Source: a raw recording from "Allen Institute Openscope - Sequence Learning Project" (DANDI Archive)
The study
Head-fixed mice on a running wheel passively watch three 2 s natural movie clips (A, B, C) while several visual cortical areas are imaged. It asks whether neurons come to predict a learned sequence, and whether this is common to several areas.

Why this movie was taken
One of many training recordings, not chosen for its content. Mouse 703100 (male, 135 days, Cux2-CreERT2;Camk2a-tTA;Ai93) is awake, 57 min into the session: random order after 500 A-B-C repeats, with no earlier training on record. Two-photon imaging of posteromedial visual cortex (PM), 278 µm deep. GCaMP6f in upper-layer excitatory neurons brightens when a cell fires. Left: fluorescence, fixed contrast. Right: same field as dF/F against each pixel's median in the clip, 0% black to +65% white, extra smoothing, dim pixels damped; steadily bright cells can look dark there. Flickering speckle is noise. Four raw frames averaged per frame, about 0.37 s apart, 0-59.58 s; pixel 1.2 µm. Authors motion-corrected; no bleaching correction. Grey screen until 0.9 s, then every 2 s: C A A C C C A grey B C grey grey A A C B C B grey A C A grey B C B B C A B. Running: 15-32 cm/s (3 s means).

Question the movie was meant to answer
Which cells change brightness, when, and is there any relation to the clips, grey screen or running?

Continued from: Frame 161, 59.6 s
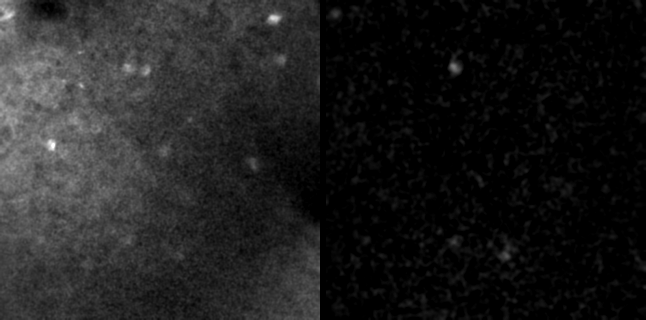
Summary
Upper-layer excitatory neurons in PM combine visual input with signals such as running and arousal. Spikes admit calcium, so GCaMP6f reports firing with a delay and a decay. Over the minute, firing was sparse and passed between cells. One cell was already active in grey (0.0 s) and burst again in B (51.4 s). Two different neurons about 100 µm apart gave the clearest dendritic bursts: the early-bursting neuron at 7.4 s, and the central neuron at 19.4 s, just after two other cells fired at 19.0 s, and again at 23.1 s in grey. A cell near the central neuron burst twice in grey (21.6 and 22.7 s). Activity was weaker at 27-35 s, recovered around 41-42 s, then stayed sparse, with flares at 45.4, 48.0, 51.4 and 58.5 s. Neuropil brightened by about 11-12% at 23.1 and 32.8 s. Dendrites usually faded before somata, fitting faster calcium clearance in thin branches.

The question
The movie answers this partly. The strongest bursts follow no clip reliably: the central neuron burst once in C and once in grey, and stayed quiet in most Cs. Weaker or intermittent responses do favour clip moments. A small soma rose late in B (18.2, 36.5, 48.4, 52.5 s), another 0.7-1.2 s into six of seven Bs, a corner cell 1.6 s into four of eight As, and two somata beside the grey-active cell, a mid-field cell and a tiny neurite in several Cs. Across the field, B- and C-timed activity exceeded shuffled clip labels (p about 0.03 and 0.01); A and grey did not. In the same field a day later, the late-B soma, corner cell and neurite kept their preference, while the other B cell did not clearly. The field-edge spot of 8.2-11.9 s did not stay C-locked. Running is barely testable: speed is known only as 3 s means and the mouse never stopped. Total activity tended to be lower at higher speed (r about -0.5, 20 bins, insecure), the direction often seen in PM (PMC8967903). No complete A-B-C occurs, so sequence prediction is untested.

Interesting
1. The central neuron's soma cleared within about 0.7 s after 19.4 s but took over 3 s after 23.1 s, both times with lit dendrites. It may fire bursts of different sizes, with back-propagating spikes opening dendritic calcium channels; in layer 5 of V1, dendritic calcium also decays faster than somatic (PMC6974354). I am confident of the dendritic signal, less so of its cause. Faster imaging with targeted electrical recording would test it.

2. The same thin beaded processes lit in four of five grey periods (about 0.7, 21.6, 38 and 46 s), never starting in a clip, and again in both grey periods a day later. They could be axons or out-of-plane dendrites carrying grey-evoked, offset or internally generated signals. Confidence in the grey link is fairly high, in their identity low. Volumetric tracing and axon-targeted GCaMP, with varied grey durations, would test it.

3. The steadily bright soma changed little, apart from a rise of about 20% at 32.8 s that decayed like calcium, so it can probably still fire. It could have strong expression, high resting calcium or poor health; GCaMP filling its nucleus would favour the last, since nucleus-filled neurons respond abnormally (PMC9699699). High-resolution imaging and a calcium-insensitive marker could separate these.

